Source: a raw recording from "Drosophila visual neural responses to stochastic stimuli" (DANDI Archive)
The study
T4 (light edges) and T5 (dark edges) are direction-selective neurons of the fly optic lobe that compare signals from neighbouring points in space. The authors altered ion channel expression in single cell types of this circuit to ask how input timing relates to the speed tuning of motion detection.

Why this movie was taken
It is one recording of many, not chosen for what it shows. By its label it is a genetic control: a slo RNAi transgene with no target cell type. A living female fly was imaged by two-photon microscopy (930 nm); T4 and T5 express GCaMP6f, brighter when calcium rises. Left: fluorescence, fixed contrast. Right: dF/F against each pixel's 25th percentile in the clip, from -97.8% (black) to +366.9% (white), so no change is dark grey. The session used visual stimuli, but those shown here are not stored. The clip covers 0 to 59.69 s, the first 780 of 12762 raw frames, four averaged per frame (about 0.31 s at the stated 13 Hz), so faster events are blurred. Stored frames appear already motion-corrected; 75 were moved back, which can leave black margins and jumps. Stripes or uniform flicker are probably stray stimulus light. Scale and orientation unknown; no structures are labelled.

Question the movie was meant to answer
Does calcium in the labelled neurons change during this minute, and if so where, when and for how long?

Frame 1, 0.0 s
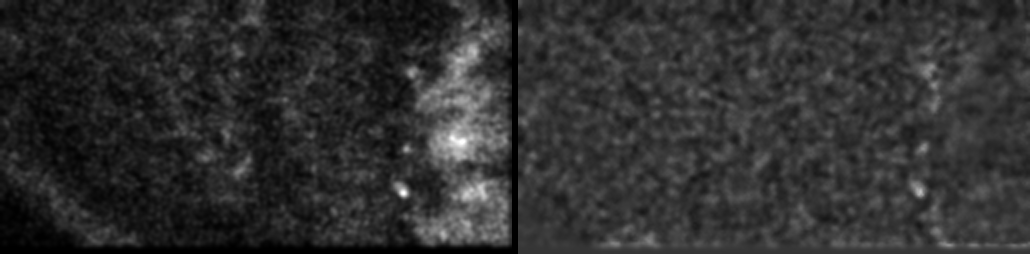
T4 and T5 neurons in this living fly are the first cells in their pathways to respond strongly to motion in one direction. From other work, T4 dendrites collect light-edge signals in the medulla and T5 dendrites collect dark-edge signals in the lobula. Both send axons to four lobula plate layers, one per preferred direction (PMC7069908). Each dendrite combines inputs from neighbouring points in space that differ in delay and sign, so the preferred sequence depolarises the cell, calcium channels open and GCaMP6f brightens. The study alters channels that shape those delays. Slo is a calcium-activated potassium channel, but with no driver for the RNAi here, its levels should be normal, making this a reference for intact timing.

At the start, most of the labelled tissue sits near its baseline calcium. GCaMP6f is strongest in a patchy band along one side, probably densely packed T4/T5 neurite or terminal neuropil, yet dF/F there is nearly flat, so this brightness mostly reflects indicator density and resting calcium. A few small spots beside the band are raised in dF/F. They could be active processes, but a slight tissue shift at this steep edge would look the same. The dim remainder is also labelled: faint puncta and a small ring of neurites stand above the photon noise, probably T4/T5 processes with low resting calcium.

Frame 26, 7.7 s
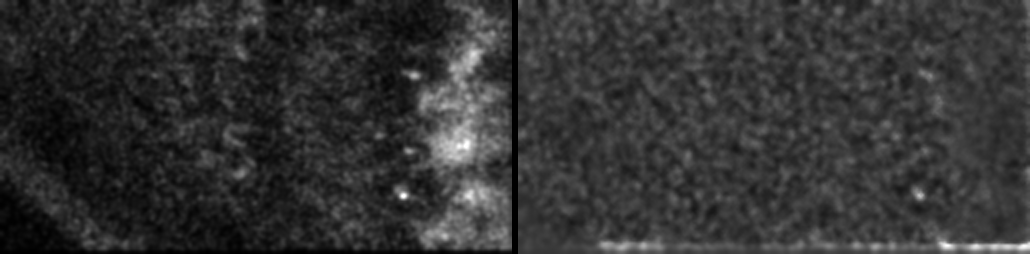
T4 and T5 neurons show no clear calcium response over these 8 s. Across the dense neuropil, dF/F stays almost flat, so there is no sign of many cells being driven together. From other work, T4 and T5 respond weakly unless motion matches their preferred direction, so this quiet could mean no effective stimulus here, but the stimulus is unknown.

A thin strip along the neuropil's edge is raised at 1.2 to 2.5 s, then fades by about 5 s, while the small spots beside it dim more slowly. GCaMP6f usually decays within about a second of a brief calcium rise, so real activity would have to be sustained. The spots and edge shift together by a small distance, making tissue drift across a steep brightness boundary the likelier cause and weakening the active-process reading. The spots themselves persist in the fluorescence, so they are probably labelled neurites or varicosities. The bright rim is a motion-correction margin.

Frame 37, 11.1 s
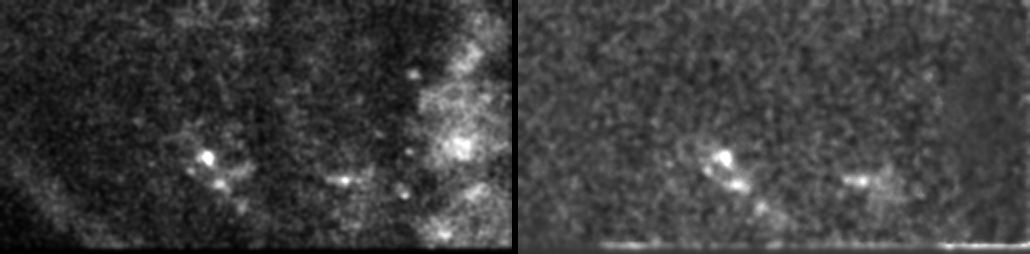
T4 and T5 neurites now show the first convincing calcium rises, all in the dim tissue beside the dense band. One thin process is plain by 8.6 s, brightest at 8.9 to 9.2 s and nearly gone by 9.8 s, a time course that fits brief calcium entry followed by clearance and GCaMP6f decay. A fainter process lights near it.

From about 8 s an even glow also builds across the field, by nearly the same amount where there is no tissue as where there is, so it is probably stray light from a brightening display rather than calcium.

At 10.5 s, two separate clusters brighten at one edge of the imaged field. By 11.1 s they have dimmed, and stronger puncta have appeared farther from that edge, at both sites. This paired shift suggests successive neighbouring columns being driven, in two layers or neuropils mapping the same visual space, probably by a moving edge. If the glow marks a bright edge filling the display, these should be mainly T4 cells, which favour bright edges, as T5 favours dark ones (PMC7069908). Tissue movement is less likely, since the dense band and its spots hold position with flat dF/F.

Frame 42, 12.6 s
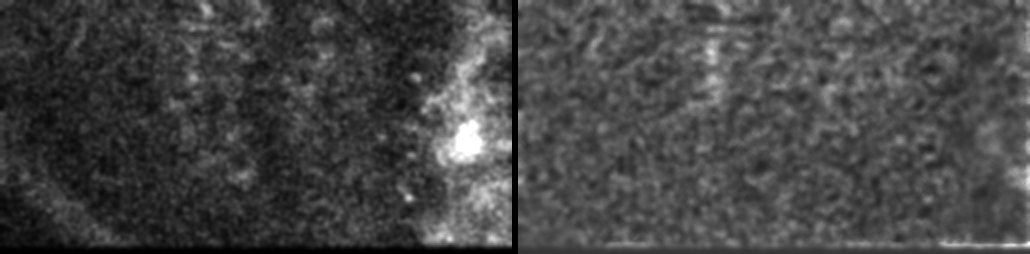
T4 and T5 arbors continue the sequence begun at the edge of the imaged field: calcium rises in one small group of neurites after another, each further from that edge. The active patch advances steadily and stays strong from 11.4 to 12.3 s, leaving only a faint row of puncta ahead by 12.6 s. Its outline changes from a bar to a ring to a branched shape, so successive arbors are probably taking part rather than one drifting spot. Each place dims within about 0.3 to 0.6 s, as expected for brief calcium entry. Spread along a single neurite would normally be much faster, so a stimulus crossing neighbouring columns still fits best, and the display glow is still rising.

The second site drops sharply by 11.4 s, but a faint signal keeps moving the same way there until 12.6 s, which supports two parallel maps of the same space.

The dense band brightens at 12.3 to 12.6 s. Its main clump reaches about 30% above rest after allowing for the glow and small shifts, several times its usual fluctuation. This is probably a modest calcium rise, inconspicuous on a dF/F scale that spans several-fold changes, although a slight focus change could contribute.

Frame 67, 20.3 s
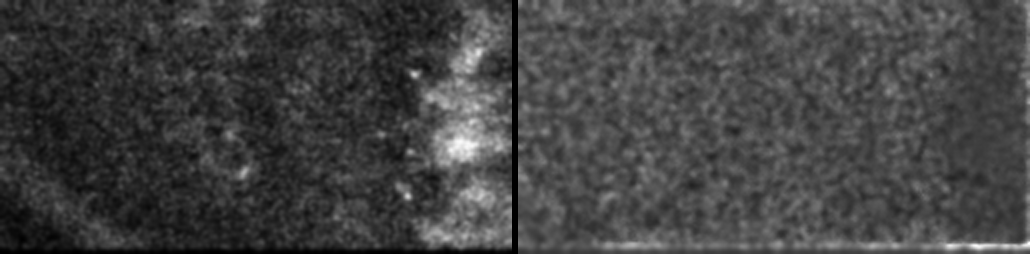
T4 and T5 neurons fall back to resting calcium by 13.5 s and stay there to 20.3 s. The last row of active puncta is gone, and nothing lights further along its path. The sequence therefore left no lasting calcium rise: entry probably ceased once synaptic drive ended, while pumps and buffers cleared the ion and GCaMP6f dimmed. The even glow, probably stray light from the display, has meanwhile reached a steady high level. If so, the neurites respond while light changes across the scene but not to steady brightness, as expected of motion-sensitive cells.

The small ring of neurites deeper in the dim tissue remains faintly visible without a clear dF/F rise, so it probably shows resting fluorescence rather than new activity. The dense band's main clump peaks at 12.9 s, about a third above rest, and has lost most of that rise by 13.5 s. The band holds nearly the same position throughout, so a brief calcium rise fits better than sideways movement, though a small focus change remains possible.

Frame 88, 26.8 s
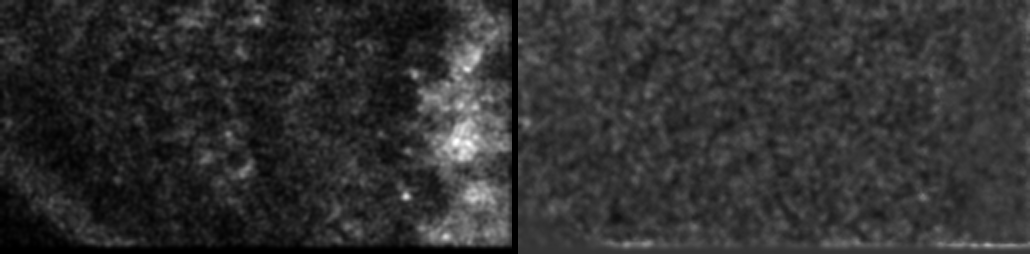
T4 and T5 neurites respond again after about nine quiet seconds, in a sequence that crosses the dim tissue the same way as the first. At 22.5 s a thin oblique row of processes and a small cluster at the edge of the imaged field are active. The strongest response follows at 22.8 s, when a branched process at the site nearer the band shines far above rest. By 23.1 s it has given way to a looser cluster of branches, and calcium is rising around the ring. Both sites then move away from that field edge: the ring neurites lead at 23.4 s, a short process beyond them at 23.7 to 24.0 s, and both are silent by 24.6 s. The ring neurites clearly can respond.

The even glow falls from about 20.5 to 25.5 s, also where there is no tissue, so the display is probably darkening. A dark edge moving the same way as the earlier bright one would explain this, and would drive mainly T5. Both bouts use the same two strips of tissue, which strengthens the reading of two parallel maps.

A rounded patch beside the dense band at 21.5 s is gone by 21.8 s. The band's texture changes with it, so a momentary focus shift is as likely as a calcium rise. The band otherwise stays nearly flat.

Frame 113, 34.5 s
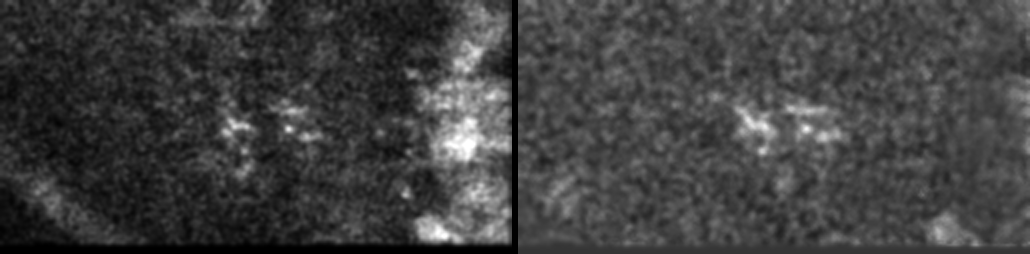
T4 and T5 neurites stay near resting calcium from 26.8 to 32.3 s, then respond again, but this time the activity crosses the dim tissue in the opposite direction. The thin process active at 8.9 s lights again at 32.6 to 32.9 s. Puncta then brighten near the far edge of the imaged field, opposite the edge where the earlier bouts began, and at 33.5 s a strong spot appears there at the site nearer the band. Both sites move toward the earlier starting edge, and by 34.5 s calcium is high in two branched groups of neurites side by side, level with each other. This again fits successive columns being driven, by motion reversed relative to the first two bouts.

The two active strips have also changed: both now lie between the pair used earlier. In other work T4 and T5 cells preferring opposite directions end in different lobula plate layers (PMC7069908), so these may be adjacent layers taking over.

The even glow rises from about 32 s, as before the first bout, so a bright edge is the likely drive. A rounded patch at the dense band's margin rises from 34.2 s, peaking nearly 80% above rest at 34.5 s. The band's main clump rises about 20% at 33.8 s with little movement, probably a modest response too.

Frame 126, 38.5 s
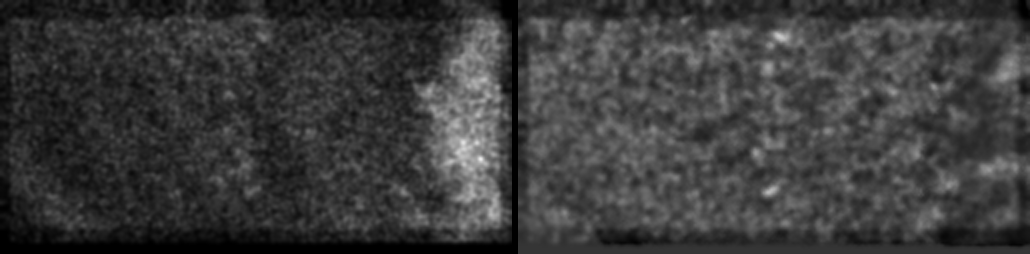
T4 and T5 neurites complete the reversed sequence with its strongest response, then return to rest. At 34.8 s the group farther from the band passes activity toward the ring, and by 35.1 s the branched groups of 34.5 s are silent while calcium rises steeply in a compact knot beside the ring, with a fainter oblique process trailing from it. At 35.4 s only neurites at the field edge, where the first two bouts began, are still active, so the sequence ends where those started. By 35.7 s dF/F is flat; each site clears within about 0.3 to 0.6 s, and the ring stays faintly visible from resting fluorescence. The patch at the dense band's margin fades over the same moments while the band holds position, which favours a real local response there over tissue shift.

The neurites then show no clear rise through 38.2 s, as the display glow climbs to its high level. The correction margin widens from 37.5 s, so the fly's brain has probably begun to move. At 38.5 s the dense band loses its internal clumps because the averaged frame mixes two alignments, as its doubled margins show. The scattered dF/F spots cannot be taken as new activity.

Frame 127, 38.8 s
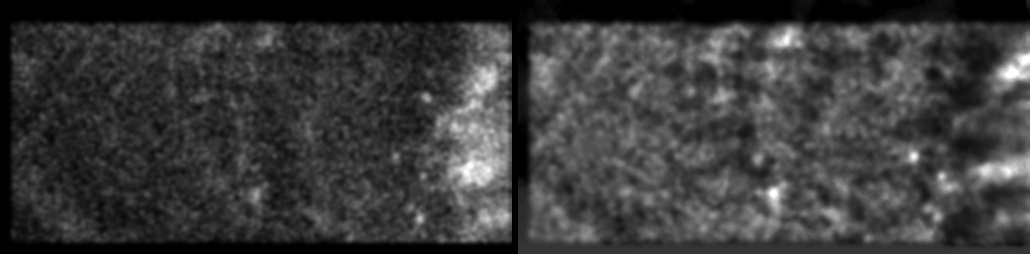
The fly's brain is displaced, but T4 and T5 calcium stays close to rest. Dense neuropil regains its separate bright clumps in a new position, and dF/F shows strong bright patches directly beside dark troughs. Once the tissue is lined up with its earlier position, those pairs vanish and the band, its varicosities and most of the dim tissue are nearly flat. The pattern therefore comes from bright tissue lying over baselines measured elsewhere, because this frame is left at its uncorrected position. The blur at 38.5 s was two alignments averaged together.

The spots in the dim tissue mostly disappear with the same realignment, so they are resting neurites. One place near the edge of the imaged field may be starting to rise. The display glow is steady and high, so no moving edge is evident to drive a wave of responses. A muscle contraction or struggling by the fly could move the brain this way, but the cause is not visible.

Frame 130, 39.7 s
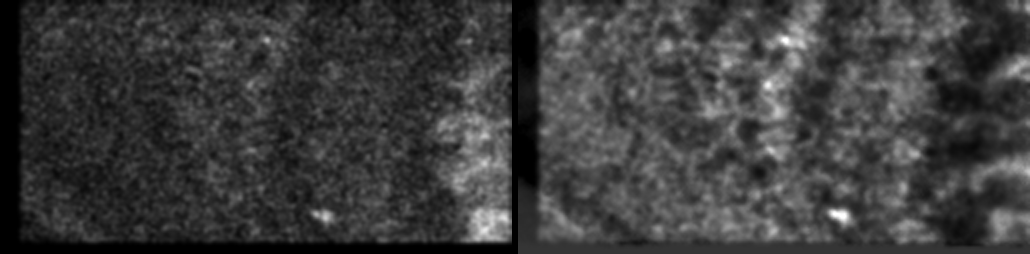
A different plane of T4 and T5 tissue comes into focus while one neurite probably shows a local calcium rise. The dense neuropil loses its bright clumps one after another, takes on a new texture and, even when the tissue is lined up with its earlier position, dims by about a quarter by 39.4 s; the varicosities beside it fade too. A shift in depth explains this better than calcium falling in the whole band.

In the dim tissue, dF/F rises in broken strips running roughly parallel to the band from 39.4 s. They remain after realignment and begin as the band dims, so they are probably layers of neurites entering the focal plane, although weak synaptic drive cannot be excluded.

One compact spot near the edge of the imaged field appears abruptly at 39.1 s, becomes two-lobed and is still bright at 39.7 s. At 39.1 s its surroundings are still flat and the band nearly unchanged, so a local calcium rise is likelier than a newly exposed varicosity. The display glow is steady, so if this is activity, it is not part of a moving sequence.

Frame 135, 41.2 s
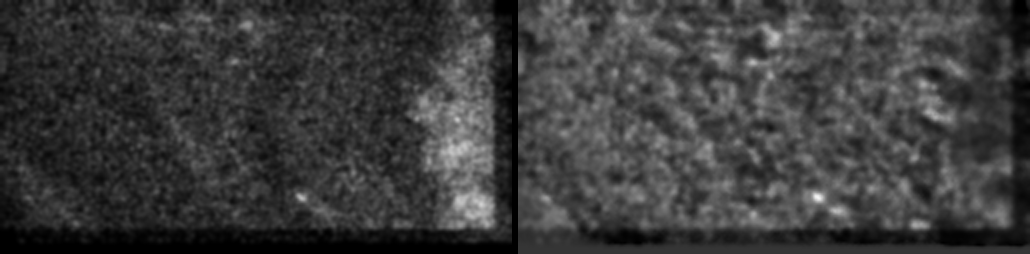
T4 and T5 tissue stays in the altered focal plane throughout, while the local response in one neurite decays and then starts again. The dense band smears at 40.9 s. At 41.2 s it regains its width and the strong light-dark dF/F pairs largely go, but this mainly reflects a step in how the frames are aligned: the band is still about a quarter dimmer than before 38.5 s and its texture has not recovered. Its calcium therefore probably changed little. The strips in the dim tissue persist to 40.9 s and only weaken at 41.2 s, as neurite layers held in focus should.

The two-lobed spot behaves differently. It fades steadily from 39.7 s and is close to rest by 40.6 s, while the band and strips hardly change. Calcium clearance and GCaMP6f decay would fit, so a brief local response of about a second is likely.

At 41.2 s a spot with a short oblique process brightens at the same place relative to the band. As the focal plane is nearly constant, the same neurite, or a close neighbour, is probably responding again.

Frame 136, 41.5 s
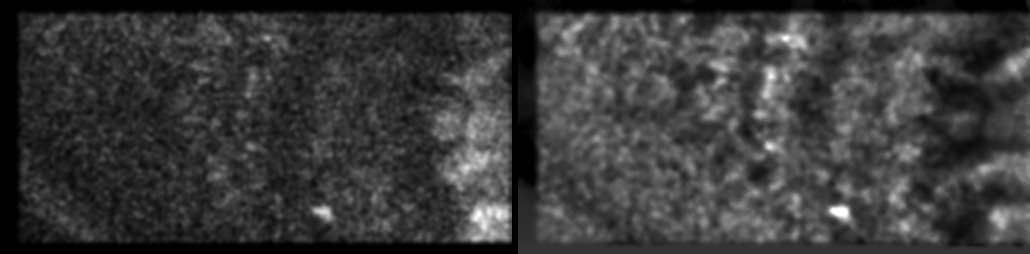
The neurite in the dim tissue reaches the peak of a second local calcium response. The spot with the oblique process sits at the same place relative to the band as the one at 39.1 s. It becomes compact and much brighter, as strong as before, while its process is lost. The band and the strips stay in the same altered plane over these 0.3 s, so a focus change large enough to do this is unlikely, and calcium entry is the better explanation.

The rest of the apparent jump is not fresh brain movement. The margin switches sides because this frame is left at its uncorrected position, so the dense neuropil again shows bright dF/F beside dark troughs, as patchy tissue over a shifted baseline should. The broken strips in the dim tissue look stronger for the same reason and are still best read as neurite layers in focus. The bright clump at the band's near end is equally explained by displacement.

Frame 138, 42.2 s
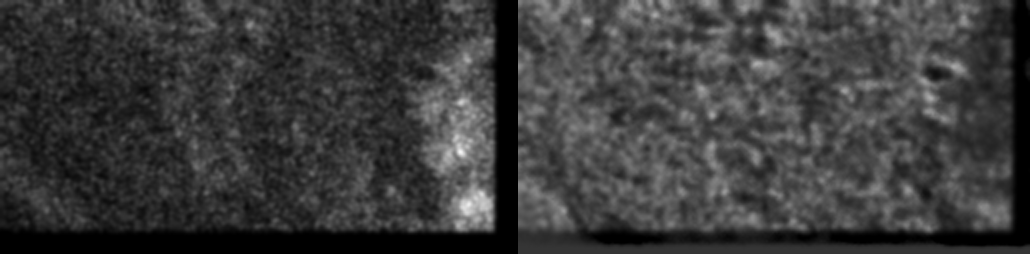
A T4 or T5 neurite ends its brief second calcium response here. The compact spot in the dim tissue loses most of its brightness between 41.5 and 41.8 s, and is back at rest by 42.2 s. The dense band and the strips nearby keep the same altered focus over the first of these steps, so calcium clearance and GCaMP6f decay are the better explanation. Both of this neurite's responses came while the display glow was steady and high, so they do not belong to a moving sequence. They could be spontaneous, or driven by something local that the glow does not report.

At 42.2 s the band's dF/F is almost flat again and the strips look weaker, but the frame has also stepped back to the corrected alignment. The band remains dimmer than before 38.5 s, so its plane has not yet recovered. The near-end clump stays bright but loses its dF/F rise with that step, so its apparent gain was displacement over a dimmer baseline rather than calcium entry.

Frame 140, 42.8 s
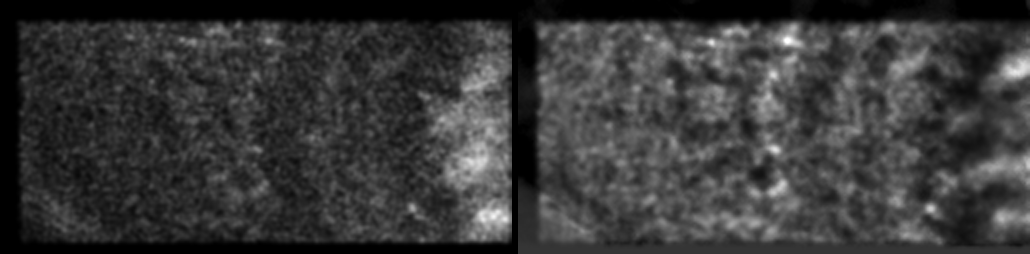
T4 and T5 neurons rest while the tissue returns to its original focal plane. At 42.5 s the dense band is almost flat in dF/F, though doubled margins show that the averaged frame mixes two alignments. By 42.8 s the band again carries strong bright and dark dF/F patches side by side, while its fluorescence clumps come back and a varicosity beside it sharpens. Lined up with its earlier position, the tissue at 42.8 s is nearly flat: its brightness and texture are approaching those before 38.5 s, and the dF/F pattern comes from an uncorrected frame rather than a new movement of the brain.

In the dim tissue, the broken row of puncta parallel to the band and the bright-dark pair at the ring neurites disappear with the same realignment, so they are displaced resting neurites. The strips seen while the plane was altered have faded too, which supports reading them as neurite layers in focus. The display glow is unchanged, so no moving edge is evident to start a new sequence.

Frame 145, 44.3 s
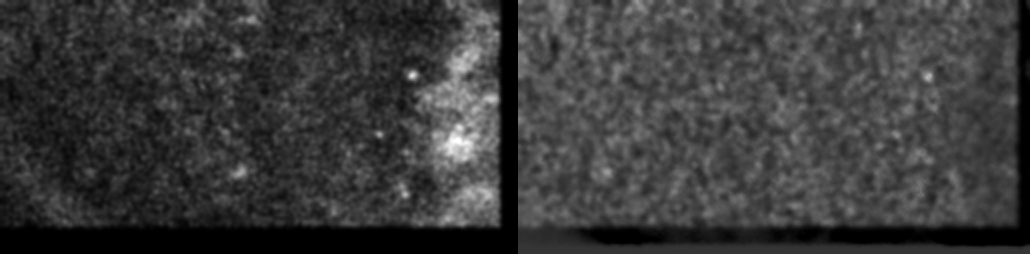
T4 and T5 neurons show no calcium response here. To 44.0 s the dense neuropil keeps its clumps and a fixed pattern of bright and dark dF/F patches, and the pattern vanishes at 44.3 s although the brightest clump is as bright as before. Lined up with its earlier position, the tissue is flat in every one of these frames, so the band's calcium hardly changed. The brain probably stays displaced by a similar amount throughout; what changes at 44.3 s is that the frame is again shown in its corrected position, as the margin switching sides indicates.

In the dim tissue, the row of puncta and the ring's bright-dark pair last through 44.0 s and disappear in the same step, much longer than the earlier responses of 0.3 to 0.6 s. They are displaced resting neurites, and alignment removes them. One punctum that looks brighter at 43.7 s disappears with them.

The plane of focus is by now close to the original, so a strong response would have been visible. The display glow is still steady, and the quiet fits the earlier plateau near 14 to 20 s, when the same neurites were also silent.

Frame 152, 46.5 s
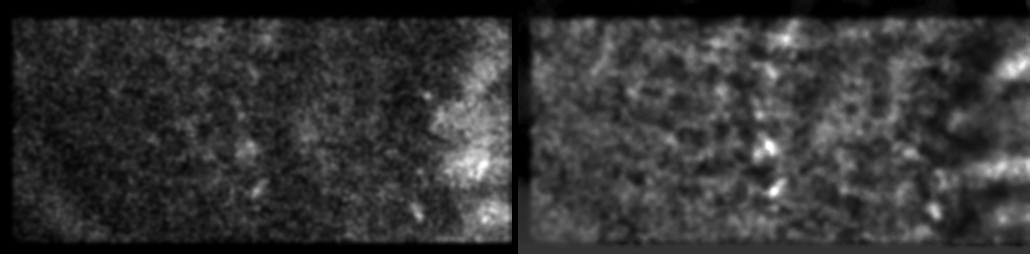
T4 and T5 neurons rest from 44.6 to 45.5 s, then begin a new sequence. The display glow starts to fall at about 45 s, as it did before the second bout, so a dark edge may be entering the scene. At 45.8 s one compact spot brightens between the ring and the band, toward the far edge of the imaged field, in both fluorescence and dF/F. By 46.2 s it has faded, and weaker puncta appear at a similar distance along the other strip. By 46.5 s faint activity lies nearer the ring. Activity is thus starting from the same side as the reversed sequence near 33 s, and in the same inner strips, which fits motion in that direction again, now with T5 probably driven. A brief dF/F flicker at the band's margin at 44.9 s could be slight movement.

The 46.2 s frame mixes two alignments, so its puncta are only tentative. At 46.5 s the tissue is again shown uncorrected: the band's side-by-side bright and dark dF/F patches vanish when it is lined up with its earlier position, and most of the apparent change in the puncta and ring goes with them.

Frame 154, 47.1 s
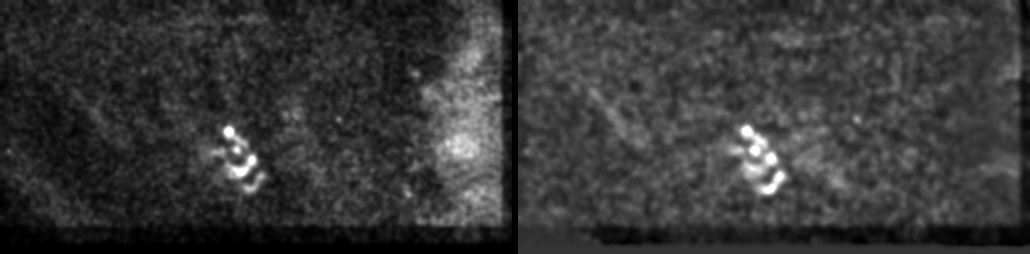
T4 or T5 neurites at the ring site now mount one of the strongest calcium responses of the minute. GCaMP6f starts rising at 46.8 s, when a punctum grows into a bright crescent and part of the ring brightens, and this remains after the displaced tissue is lined up with its earlier position. By 47.1 s the frame is back in its corrected position and the dense band is nearly flat in dF/F, yet a chain of varicosities and short branches shines far above rest. Displaced resting neurites would have vanished with that step, so calcium entry is the better explanation. Several branches are probably driven together, in one arbor or in adjacent ones.

A spot nearer the band brightens at 46.8 s and largely fades by 47.1 s. It lies further along the same strip as the spot of 45.8 s, toward the edge where the first two bouts began, so it is probably the next arbor of a second sequence running beside the first.

Both sites thus repeat the reversed direction seen near 34 s, while the display glow falls. Strong activity near the ring came around 11.5, 23.4 and 35.1 s, so it recurs about every 12 s.

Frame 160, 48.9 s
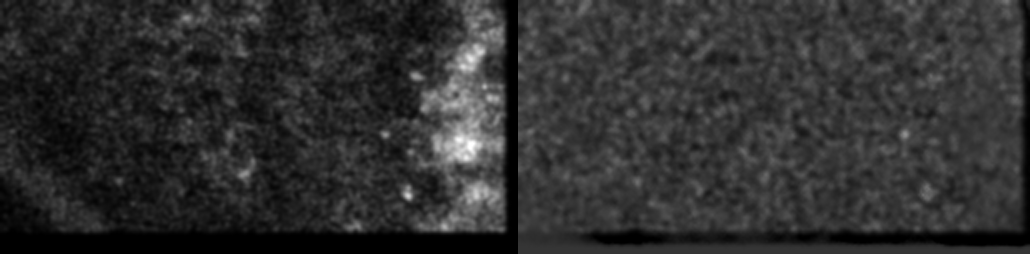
T4 or T5 neurites at the ring site end their strong response quickly, while the reversed sequence runs on to its end. By 47.4 s most of the varicosity chain has fallen to rest, leaving one compact spot and a faint punctum, and by 47.7 s dF/F there is flat. The dense band holds position, so calcium clearance and GCaMP6f decay fit better than a focus change. The ring's faint remaining glow is again resting fluorescence.

As the ring fades, small puncta brighten at the edge of the imaged field, between the ring and the band, at 47.4 to 47.7 s, with a faint curved neurite left there at 48.0 s. This is the edge where the first two bouts began and where the reversed bout ended at 35.4 s, so successive arbors have probably been driven across the whole field in the reversed direction.

Beyond the ring, on the side away from the band, a thin oblique process, already raised at 47.1 s and missed in my last note, is clearest at 47.7 s and almost gone by 48.0 s. It outlasts the ring response, suggesting a second site with different timing.

From 48.3 s the neurites are quiet and the display glow sinks to its low level; slight dF/F spots beside the band at 48.9 s are not secure responses.

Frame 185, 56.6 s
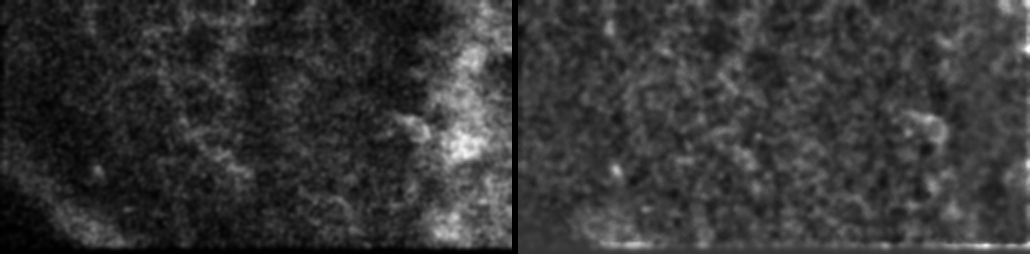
T4 and T5 neurons show no secure calcium response in the moments sampled here; the fly's brain has instead drifted so that different neurites lie in focus. A hooked process beside the dense band is faint at 50.2 s, clear at 51.4 and 52.9 s, thinner at 54.2 and 55.4 s, and strong again at 56.6 s. The small varicosity next to it does roughly the opposite, sharpest at 54.2 to 55.4 s. Calcium entry would not readily produce that exchange, but tissue moving back and forth in depth would, and the band's texture and the margins change too.

At the ring site, an oblique row of neurites is clearest at 51.4 s and again faintly visible at 56.6 s, so it probably also follows the plane.

The spot near the tissue edge persists from 50.2 to 56.6 s, far longer than earlier responses, which suggests a resting varicosity. Its peak at 52.9 s might include a small calcium rise.

Gaps of over a second could have hidden brief responses. On the roughly 12 s rhythm, the ring's next bout would be due after this interval, near 58 to 59 s.

